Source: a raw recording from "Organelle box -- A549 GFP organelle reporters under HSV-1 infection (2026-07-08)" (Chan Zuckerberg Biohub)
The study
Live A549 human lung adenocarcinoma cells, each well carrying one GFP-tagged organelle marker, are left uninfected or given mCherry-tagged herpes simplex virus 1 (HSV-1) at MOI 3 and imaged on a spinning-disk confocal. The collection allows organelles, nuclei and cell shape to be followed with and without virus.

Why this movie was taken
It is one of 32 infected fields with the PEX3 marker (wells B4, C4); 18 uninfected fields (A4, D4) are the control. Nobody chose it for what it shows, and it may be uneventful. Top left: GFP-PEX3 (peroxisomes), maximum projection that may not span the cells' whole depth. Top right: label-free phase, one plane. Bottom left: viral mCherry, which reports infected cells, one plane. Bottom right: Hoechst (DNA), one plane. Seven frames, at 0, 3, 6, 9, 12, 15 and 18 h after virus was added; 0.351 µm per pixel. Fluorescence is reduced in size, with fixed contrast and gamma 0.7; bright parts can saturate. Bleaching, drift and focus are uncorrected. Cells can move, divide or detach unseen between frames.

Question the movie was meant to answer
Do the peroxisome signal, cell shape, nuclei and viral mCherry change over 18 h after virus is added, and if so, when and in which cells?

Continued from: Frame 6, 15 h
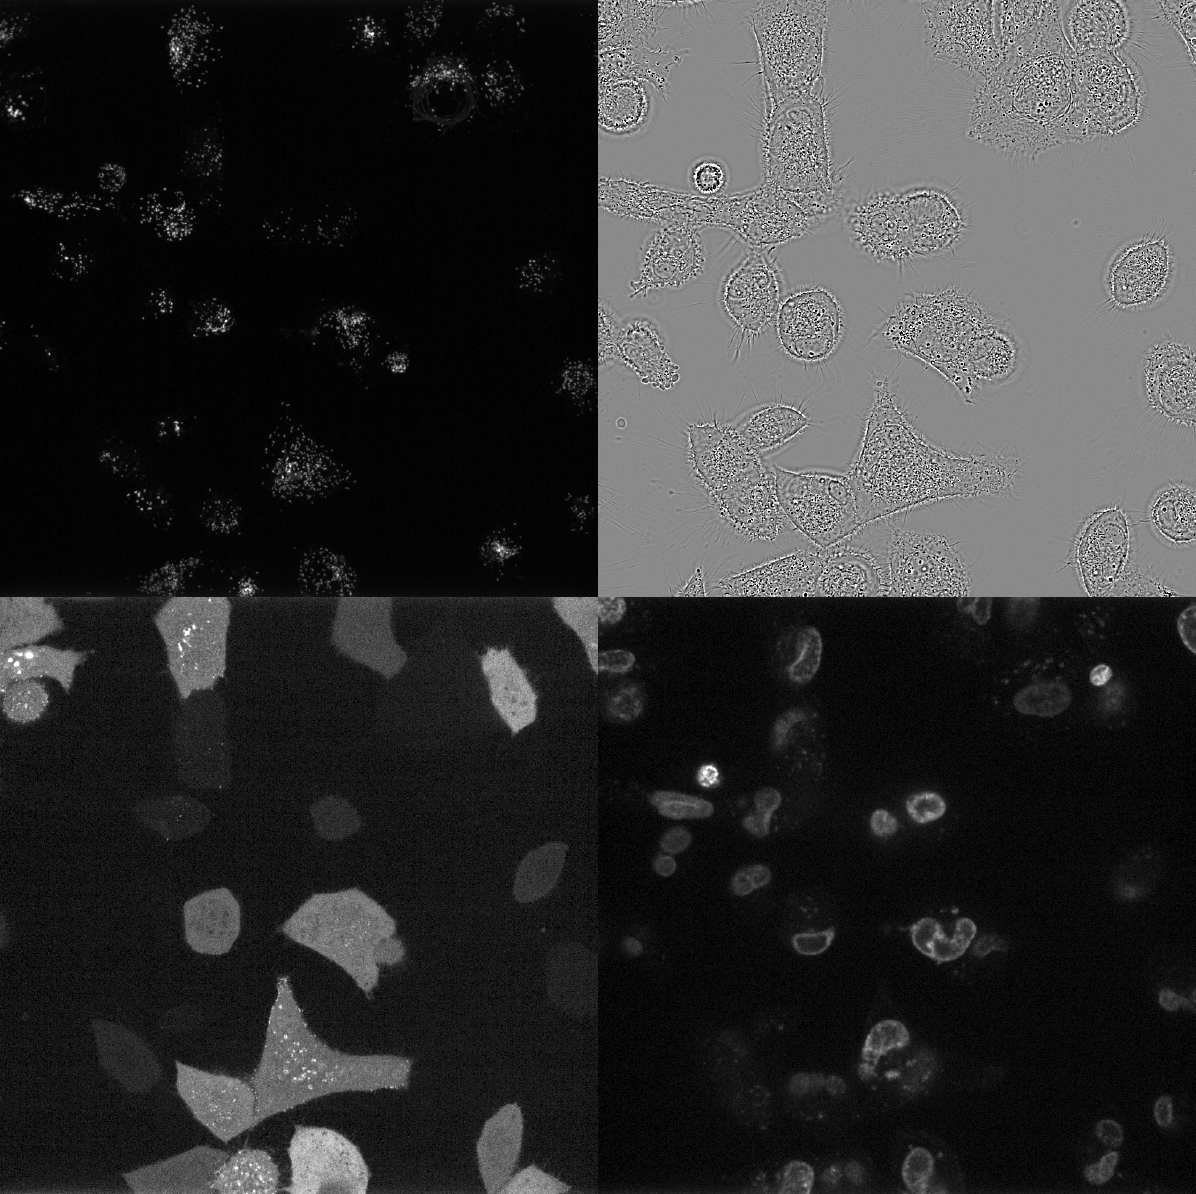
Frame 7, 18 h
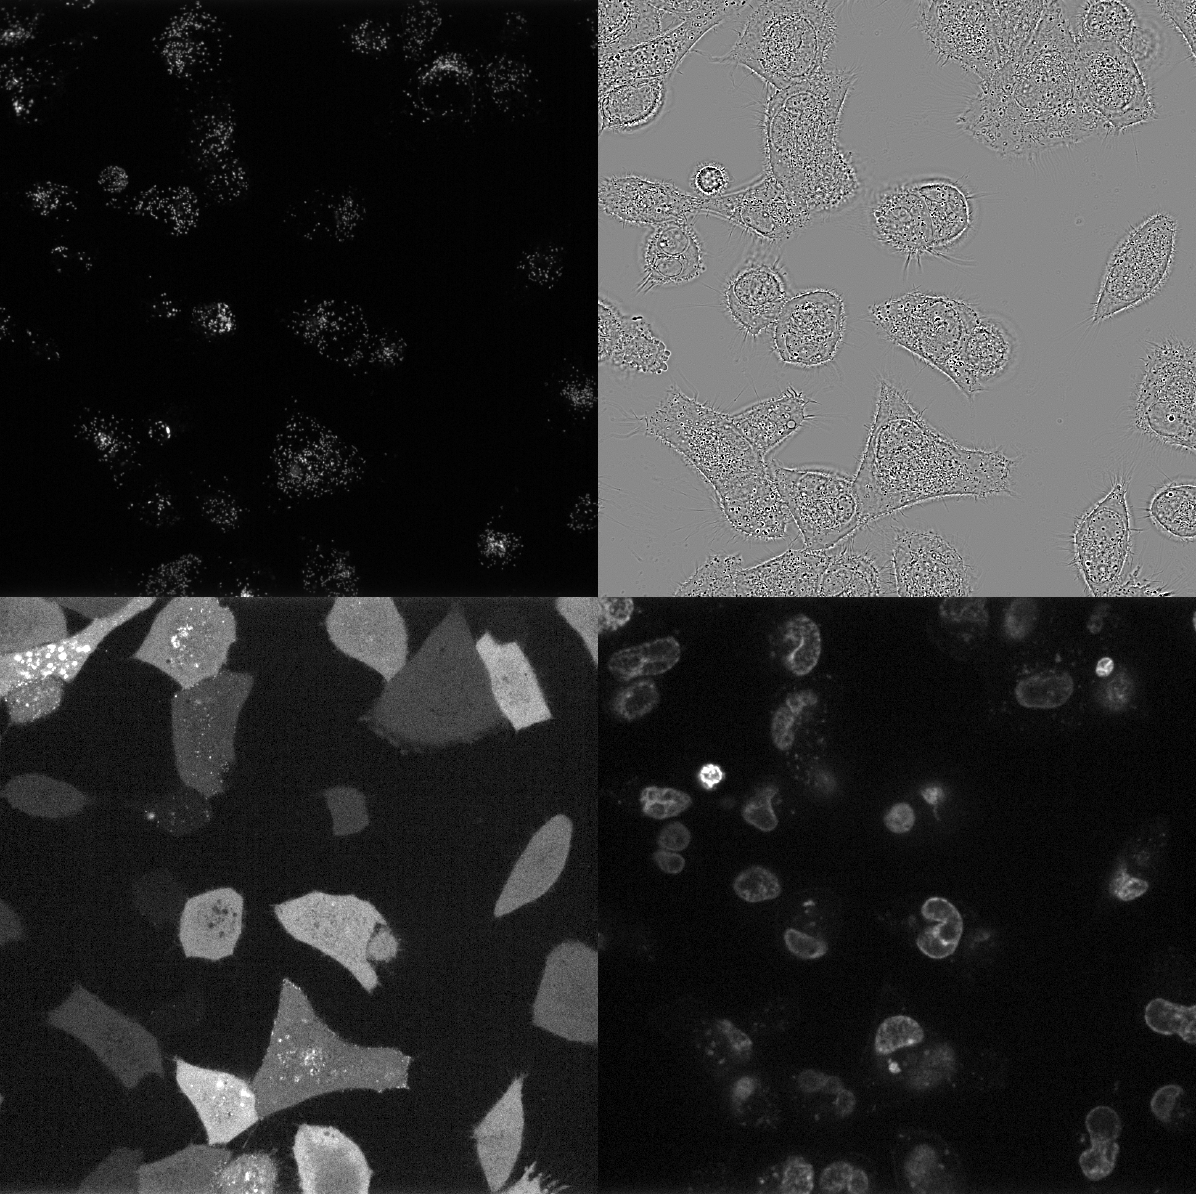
By 18 h, viral gene expression reaches most cells but is still out of step. The broad cell with the PEX3 filament basket at 15 h is now plainly mCherry-positive. Its filaments have largely gone, leaving puncta and faint traces, so the rearrangement was transient. Other late starters brighten as they spread or elongate, while the triangular cell has stopped brightening, perhaps at a plateau.

mCherry-rich globules now pack the elongated cell at the upper edge, more of them than at 15 h and up to about 5 µm across; they are probably swollen vesicles or protein aggregates. The isolated round cell instead keeps mCherry-excluding holes beside its nucleus, now more distinct, where peroxisomes crowd; they look too large to be single peroxisomes, so vacuoles are likelier.

In the adjoining pair, a small tailed DNA body replaces the positive cell's rimmed nucleus, through collapse or movement out of focus. Other infected nuclei remain curved or rimmed, whereas the newly positive broad cell keeps an oval, textured one.

Peroxisomes persist as puncta that follow cell shape, but with only about a third of the field's starting PEX3 signal. Contraction preceded detectable mCherry in many cells and partly reversed. Uninfected wells stayed spread or filled in and kept their PEX3 signal, so both changes go with infection, and bleaching alone does not explain the loss.

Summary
HSV-1 delivers its DNA to the nucleus, where viral transcription and replication take over; tagged viral protein then accumulates. The A549 cells began flat, with perinuclear PEX3-marked peroxisomes, some already abnormal nuclei and no detectable mCherry. By 6 h one cell was clearly positive and three were at the detection limit, while many negative cells were contracting, blebbing and leaving retraction fibres. At 9 h a minority were positive, although contraction was widespread. By 12 h many were positive, and several infected nuclei had DNA pushed into rims or crescents, as expected from expanding replication compartments (PMC6832731). By 15–18 h most cells were positive at very different levels, probably reflecting differences in viral dose and cell state. Early positives gained mCherry puncta or globules, and several contracted cells re-spread, so infection did not cause wholesale detachment of visible cells. Peroxisomes stayed punctate, packing into contracted bodies and dispersing again in spread ones, while the field's PEX3 signal fell by about 60%.

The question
Yes, all four change. Viral mCherry: one clear cell at 6 h, a minority at 9 h, many at 12 h and most by 18 h. Nuclei change in several positive cells from 12 h, clearest in the central pair and isolated round cell; earlier fragmentation confuses other cases. Median in-plane nuclear area falls from about 200 µm² at 6 h to 90–120 µm² from 12 h, partly because rounded cells lift their nuclei out of focus. Cell shape changes by 6–9 h, often before detectable mCherry; cell cover falls from 81% to about 50%. Three uninfected fields from both control wells stay spread or fill in, whereas two more infected fields, one from another well, retract from 9–12 h, so contraction goes with infection. PEX3 signal falls mainly from 9 h, by 57–64% in the three infected fields, against −8% to +46% in uninfected ones. Bleaching alone cannot explain that, though rounding beyond the imaged depth may contribute. Peroxisome number shows no rise. Three-hour gaps and cell movement limit tracking and exact timing.

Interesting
Contraction precedes detectable mCherry, then partly reverses. Cells contracted at 9 h later became positive, including the central pair, whose larger cell re-spread by 15 h. Its absence from uninfected wells makes handling or light stress unlikely; early viral remodelling of adhesion and actomyosin is possible. Confidence is high in the sequence and link to infection, low in the mechanism. Compare UV-inactivated virus and ROCK inhibition.

PEX3 signal is lost although HSV-1 is reported to increase peroxisome biogenesis (PMC9366835). Viral host shutoff (PMC7925104) lowering GFP-PEX3 synthesis is a plausible cause, not tested here. Confidence is high in the fall, low in the cause. Test with full-depth stacks, endogenous PMP70 and a vhs-deficient virus.

mCherry enters large globules in upper cells from 15 h, while the isolated round cell has mCherry-free holes. These could be swollen endosomes or aggregates, and vacuoles, respectively. Confidence is moderate that they differ. Test with LAMP1, glycoprotein and capsid staining, or electron microscopy.

PEX3 labels a perinuclear basket of fine filaments at 15 h in a broad cell that is only faintly mCherry-positive then; it has largely gone by 18 h. Tubular peroxisomes, or PEX3 on the ER or a filament cage, could explain this; sharp puncta beside the filaments argue against motion. Confidence is moderate that it is real, low in its identity, and it is one cell. Test with faster z-stacks, catalase or PMP70, and ER and vimentin markers.

